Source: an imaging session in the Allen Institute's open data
# Cells that fire between pictures: deep visual cortex in a running mouse

Flash a picture at a mouse and its visual cortex answers. In the patch of deep cortex described here, that is only about half of what happened. While the mouse ran, nine of 100 excitatory neurons were suppressed by pictures and fired in the grey gaps between them. Those nine produced 42% of all the activity detected, over half of it from one cell. When the mouse sat still, their share dropped to 14%. When she ran in front of a continuous film, which has no gaps, their share was 6%.

These "gap cells" might seem to await the next picture, or to report a missing one. Their behaviour suggests something simpler: they fire on a blank screen, running boosts them, and pictures interrupt them. Yet how strongly each one came back depended on which picture had just gone.

## The circuit and the experiment

The primary visual cortex is the first cortical stage of seeing. Its excitatory neurons combine signals from the eyes, relayed through the thalamus, with local inhibition and with inputs that report arousal and movement. The cells here lay 375 micrometres below the surface, nominally the upper part of layer 5, a layer that sends output to other cortical areas and to structures below the cortex.

The mouse was a 132-day-old female from the Allen Institute's Visual Behavior project. Her excitatory neurons made GCaMP6f, a protein that brightens when a cell fires, and a two-photon microscope imaged them 31 times a second. The 100 cells are those that stood out in the images, and a few may be thick dendrites. Below, a "response" is a rise in a cell's brightness. "Activity" is the summed size of the sharp calcium events that stand out from noise, a measure that favours bursts and misses many single spikes.

The mouse had been trained to lick for water when a repeating picture changed, and had seen these eight natural pictures in 20 earlier sessions. This was her first passive session, with the spout withdrawn. For an hour, pictures appeared for 250 milliseconds, separated by 500 milliseconds of grey. The picture changed 360 times, and on 179 occasions it was simply left out. Five minutes of grey came before and after, followed by ten showings of a 30-second film.

The mouse added an experiment of her own. She ran during 44% of the flashes, typically at 43 centimetres a second, and sat still during 54%. The two states alternated in stretches of many minutes, so the effect of running can be separated from the passage of time. All measurements below come from this one session.

## Two groups of cells take turns

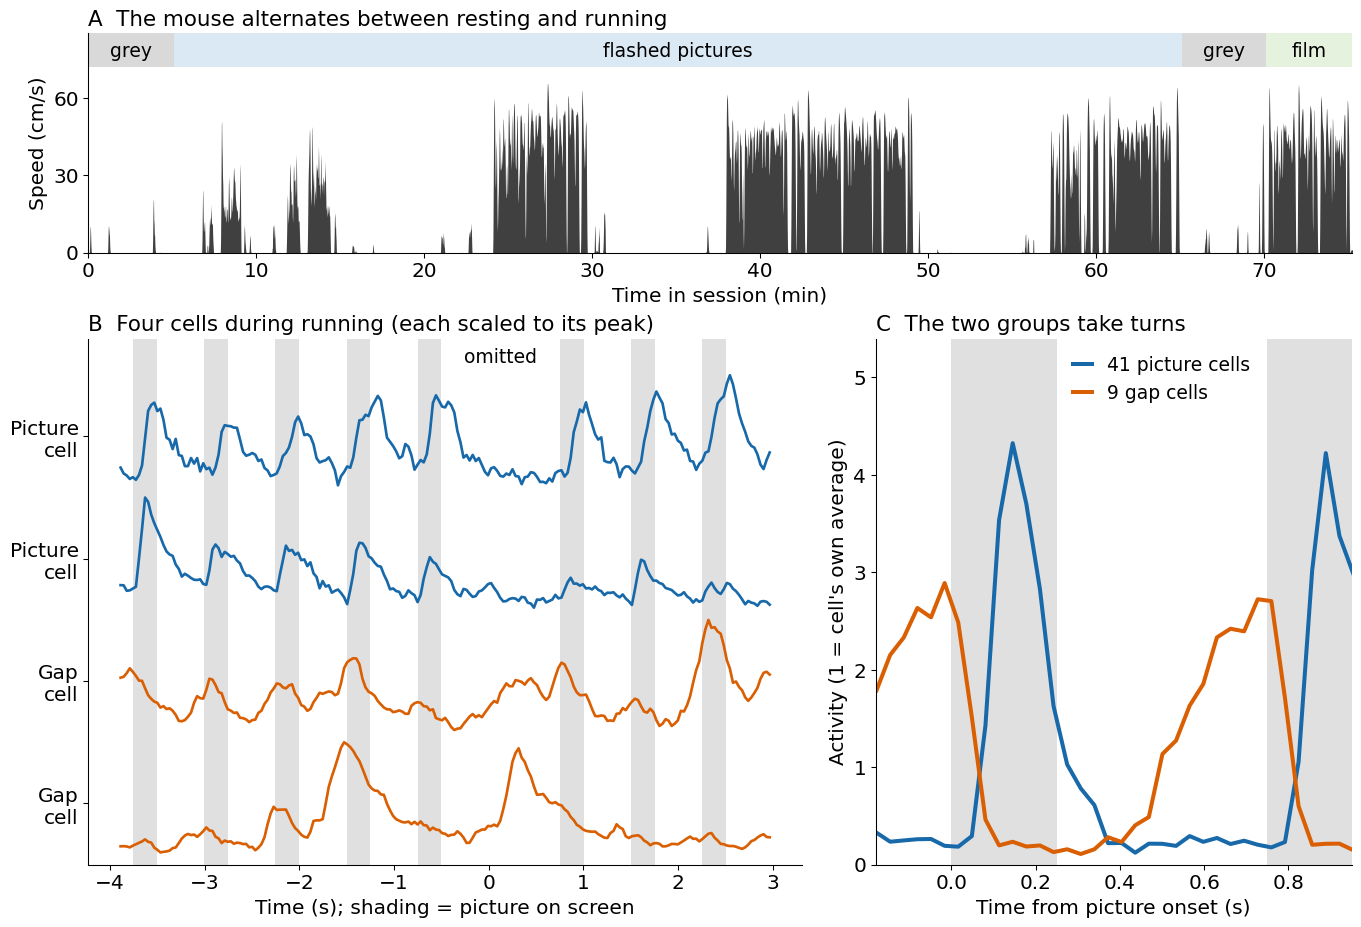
Forty-one cells brightened reliably, by at least 2% beyond their surroundings, to one or more pictures. These "picture cells" were choosy: 24 answered only one of the eight pictures, and nine answered two. Their activity began about 80 milliseconds after a picture appeared and peaked near 150 milliseconds (panel C).

The nine gap cells did the reverse. Within about 110 milliseconds of a picture's arrival, their activity had fallen by roughly 90%. They stayed quiet for about 200 milliseconds after it vanished, then climbed until the next picture cut them off. Because calcium fades slowly, their brightness peaks just as that next picture arrives (panel B, a clear stretch chosen as an example). The climb is an average: during running, the typical gap cell gave a detectable event in only about one gap in nine.

The gap cells were scattered among the picture cells, and no cell belonged to both groups. They were far from equal. One alone supplied 23% of all activity during running, while the busiest picture cell supplied 18%. Without the busiest gap cell, the other eight still supplied 24% of what remained. Several more cells showed a faint version of the same pattern, so nine is a conservative count.

Glow from the surrounding mesh of axons and dendrites, the neuropil, cannot explain them. The neuropil brightened with each picture, and the gap cells kept their opposite timing whether almost none or all of it was subtracted. Sideways movement of the brain in step with the flashes averaged only a small fraction of a micrometre.

The likely mechanism is inhibition recruited by the picture, since the gap cells shut down just as their neighbours switched on. Calcium imaging cannot distinguish this from a withdrawal of excitation. Other work offers two parallels. In electrical recordings from the same task, neurons suppressed by pictures became more common in the deeper layers (Nitzan and Buzsáki, 2025, Science Advances). In the upper layers, a similar climb between familiar pictures is typical of the inhibitory neurons called VIP cells, and rare in excitatory ones (Garrett and colleagues, 2020, eLife).

## A missing picture lets the gap cells carry on

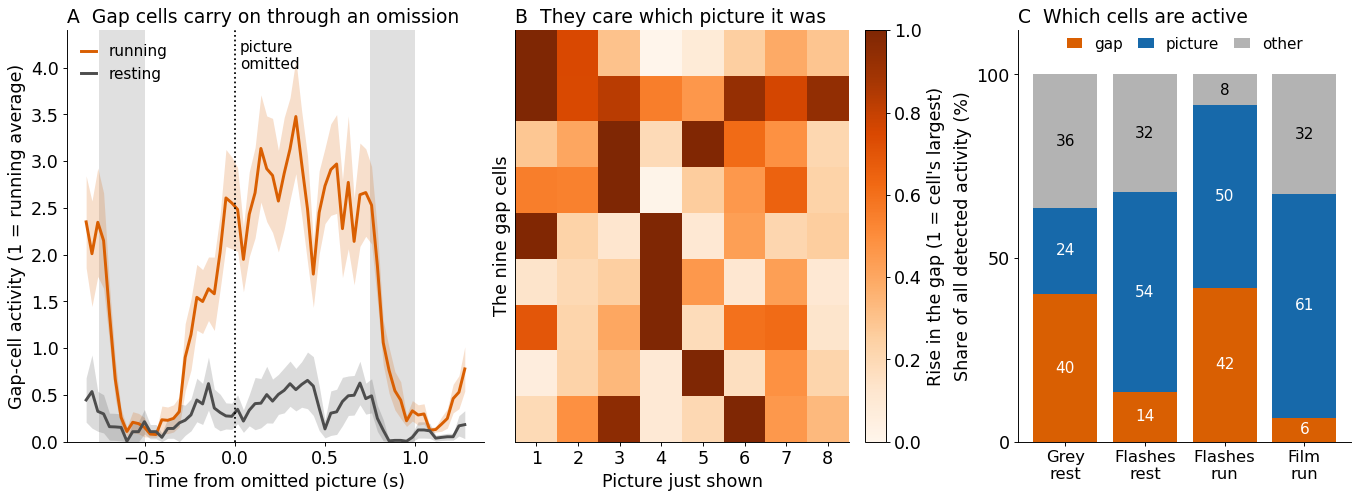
When a picture was omitted during running, the gap cells produced 84% of the activity in the extended pause, two-thirds of it from the busiest cell. Picture cells did not fill in the missing image. When their preferred picture was due but absent, they gave about 2% of their usual activity.

A cell that signals surprise should jump when the picture fails to arrive. With all nine weighted equally, the gap cells mainly held the level they had already reached (panel A). Across 81 omissions during running, their activity was 1.05 times that at the end of an ordinary gap, with a 95% interval of 0.89 to 1.22, though 27% above the moments just before those same omissions.

That average hides opposite trends. Two cells, including the busiest, went on climbing to about twice their usual end-of-gap level, while another sagged to 40% of it. The summed output of the nine therefore rose about 1.4-fold. Both climbs had begun before the picture was due, so they need not signal surprise.

The mouse herself seemed to register the omissions, although nothing was at stake. When running fast, she slowed by 4.8 centimetres a second after one, against 1.7 after an ordinary repeat.

The simplest reading is that an omission spares the gap cells one round of suppression. Nitzan and Buzsáki likewise found that firing in visual cortex ramps through omissions, with no distinct response at the expected moment.

## The gap carries a trace of the picture

If gap cells were merely released from a blanket of inhibition, they should all recover best after the same pictures. They did not (panel B above). Their patterns differed, and five different pictures ranked first among the nine cells. During running, the typical gap cell rose 2.7 times as much after its best picture as after the others, measured on trials not used to pick that picture. These patterns were nearly identical in the earlier and later running periods, with correlations of 0.79 to 0.97.

From the rise of these nine cells in a single gap, the preceding picture could be identified 35% of the time, where guessing gives 12.5%. At rest the figure was only 15%. This contrasts with the picture-suppressed neurons of Nitzan and Buzsáki, whose responses did not differ significantly between pictures.

Omissions show that the trace outlasted the usual half-second gap. Late in that gap, the cells were about three times as active after their two best pictures as after the other six. Over the next 400 milliseconds or so, with the picture missing, they were still twice as active. After that no difference was detectable, although the cells kept firing. The trace thus faded about a second after the picture vanished.

One guess is that each gap cell receives inhibition tuned to particular pictures, and recovers or rebounds accordingly. Another is that the cells respond late to the local change in light as a picture gives way to grey. Neither requires a stored prediction. Nor can one be excluded, because the timing was fixed and the picture just gone was usually the one due next.

## Running acts like a switch

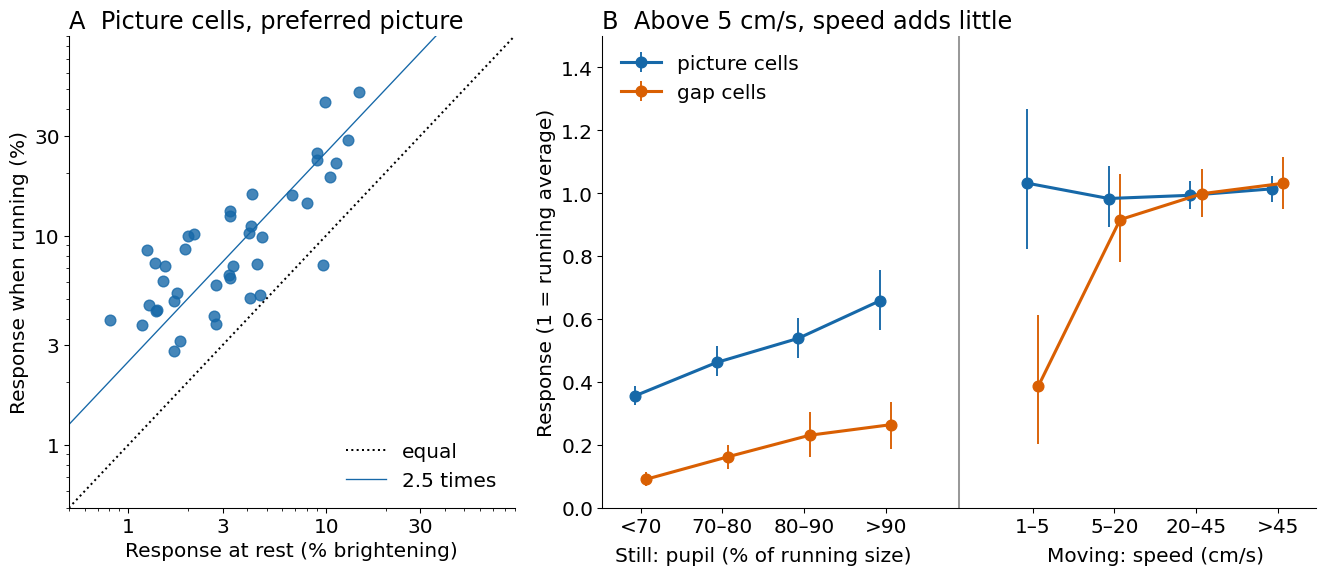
Running enlarged the preferred response in 40 of the 41 picture cells, by a median factor of 2.5 (95% interval 2.0 to 3.3). The typical response grew from about 3% to 8% brightening. The message stayed much the same, as 35 cells preferred the same picture in both states. It became easier to read: the picture cells identified a single flash correctly 96% of the time during running and about 73% at rest.

Speed hardly mattered to picture cells (panel B). They responded as strongly at 1 to 5 centimetres a second, mostly brief moments of starting or stopping, as when the mouse exceeded 45. Two to five seconds after she stopped, they were already back at their average resting level, although her pupil was still at 92% of its running diameter. Gap cells fell short of their full rise in the slowest moments, but above 5 centimetres a second they too gained little from speed.

Arousal, judged by the pupil, explained part of the effect. In the still mouse, picture responses grew from 36% of their running size when the pupil was smallest to 66% when it was widest. But even with pupil size closely matched between states, resting responses reached only about two-thirds of running ones. Matching the direction of gaze left the difference almost intact.

The nine gap cells depended on running even more. At rest their rise in the gap averaged 16% of its running size. Five of them were boosted about tenfold or more, and the other four three- to fivefold. The extreme boost belongs to that subset, which was barely detectable at rest. Cells picked out by their gap firing at rest alone gained about threefold, much like picture cells. A few neurons went the other way: eight were less active during running, including one otherwise busy cell whose activity fell fivefold.

Acetylcholine is a plausible cause of the switch. In other mice, the axons that release it in visual cortex signal whether the animal is moving more faithfully than how fast, and stimulating them enlarges responses in layer 5 (Yogesh and Keller, 2024, eLife). That matches both the depth and the step-like effect here, but acetylcholine was not measured. A release from local inhibition is another candidate, although running can excite all the main classes of inhibitory cell during visual stimulation (Pakan and colleagues, 2016, eLife).

## Repetition weakens responses, mostly in one step

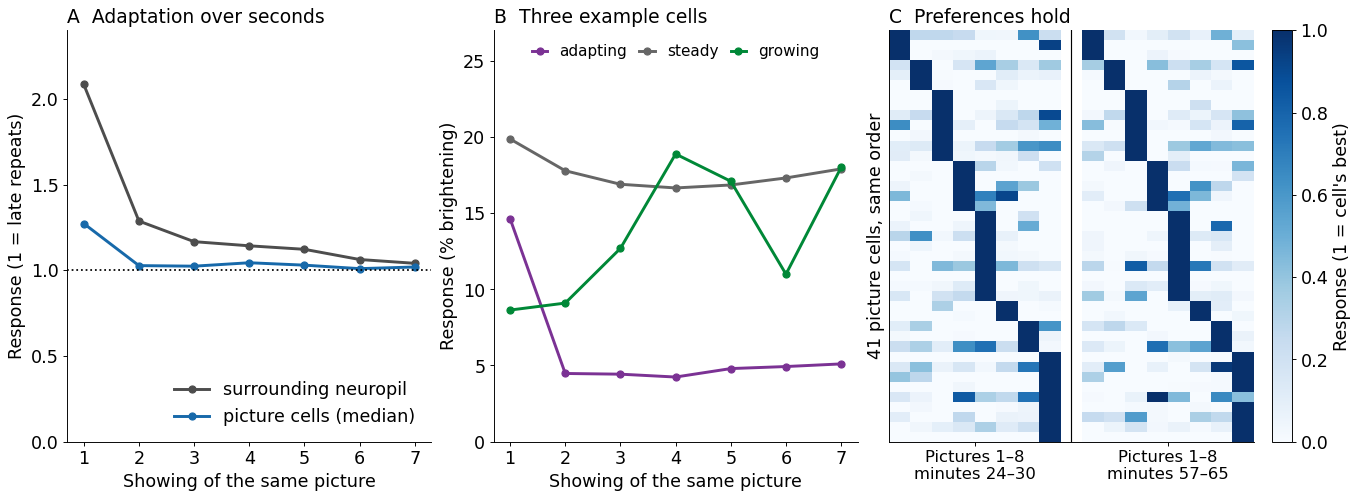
The neuropil, which pools the signals of many axons and dendrites, responded 2.1 times as strongly to a changed picture as to its fifth and later showings. Most of that advantage was gone by the second showing, and the rest faded over several seconds (panel A). The ratio was the same during running and rest, so the circuit marked changes without any reward and in either state.

Judged by brightness, a picture cell viewing its preferred picture adapted less. Its first response was typically 1.3 times the later ones, and it had settled by the second showing. Cells differed widely (panel B). Thirteen of the 41 adapted significantly, with first responses up to about three times the later ones. Three grew brighter with repetition.

Counting only the sharp calcium events, the cells adapted about as much as the neuropil or more. The first showing gave 1.9 times the later activity in total, and 2.8 times in the typical cell, and only one cell clearly grew. The first showing may be especially good at provoking bursts, but missing the small events also exaggerates such ratios.

In brightness, then, running and repetition had contrasting effects. Running multiplied the picture cells' responses by 2.5 but the neuropil's by only 1.3, whereas a change of picture did more for the neuropil than for the cells' best responses.

Synapses that weaken with use could produce the decline, and adaptation has been proposed as the short-term memory that mice use in this task (Hu and colleagues, 2021, PLoS Computational Biology). A guess for the contrast is that a change briefly recruits many weakly driven cells and fibres, while the well-matched cells keep reporting what is on the screen.

## An hour of viewing leaves preferences intact

Picture cells did not tire over the hour. Between the long run at minutes 24 to 30 and the one at minutes 57 to 65, 40 of the 41 kept the same preferred picture (panel C above). Their later responses were a median 1.15 times the earlier ones, with an interval of 0.99 to 1.23. Agreement was lower, 33 of 41, between the last run and the short, slower bouts at the start. At rest, 36 cells kept their preference from early to late. Because these cells were identified over the whole hour, any that responded only briefly would have been missed. Their steadiness would fit a circuit whose adjustment to these pictures was largely completed during the 20 earlier sessions.

Some gap cells did change. The group's rise grew across four successive running periods, from 0.78 to 1.29 times its session average, with no steady growth at rest. Four cells accounted for most of this, at least doubling between the first and last long runs, while three weakened a little. The cause could be a slow change in the animal's state, in the cells themselves or in the microscope's focus, and one session cannot tell which.

## Blank screen and film bring out different cells

With the mouse at rest before a steady grey screen, the population was still 83% as active as it was at rest during the flashes: about 70% before the hour of pictures and 105% after it. The pictures mostly changed which cells were active. On grey, the typical picture cell fell to about a quarter of its activity, while the typical gap cell became about twice as active. Gap cells produced about six detectable events a minute, against fewer than one for picture cells, and supplied 40% of the total (second figure, panel C).

Gap cells therefore need neither running nor a rhythm of pictures in order to fire. In the 37 seconds that the mouse ran in front of steady grey, their summed activity matched that during running with flashes. Two cells dominated that small sample, however, and the typical gap cell reached only half.

This spontaneous activity showed no echo of the pictures. Picture cells that shared a preference were no more likely to fluctuate together than cells that did not, with correlations below 0.01 for both. Their events were so rare on grey that a weak echo could have escaped notice.

The film reversed the balance. The mouse ran through most of it, yet eight of the nine gap cells became less active than during running with flashes, typically falling to a quarter. Running alone is thus not enough to drive them strongly. They do not strictly need an empty screen either: at least two fired in their own short stretch of the film on most showings, so the right scene can drive or release them.

The film also woke cells that the pictures had left quiet. Of the 50 cells in neither group, 24 responded reliably to a particular moment in the film, typically brightening by 26% for about a second. Picture cells were no more likely to do so, at 20 of 41. Many of the apparently unresponsive cells were therefore visually driven and selective. The film offers motion, many more scenes and less familiarity, and any of these could have supplied what eight still pictures lacked.

## What this suggests about the circuit

In this patch of cortex, one sparse and stable set of cells reported which picture was present. A smaller set fired when the picture was absent and carried a weaker trace of what it had been, for about a second. Running amplified both, turning a quiet circuit into one that alternated strongly between two populations every three-quarters of a second.

The working explanation is a state-dependent drive onto the gap cells, interrupted by inhibition that differs from picture to picture. It remains a hypothesis, resting on nine varied cells in one mouse whose connections are unknown. It predicts that their synaptic inhibition should rise at each picture, and that they should fire in the gaps even when pictures arrive at unpredictable times.

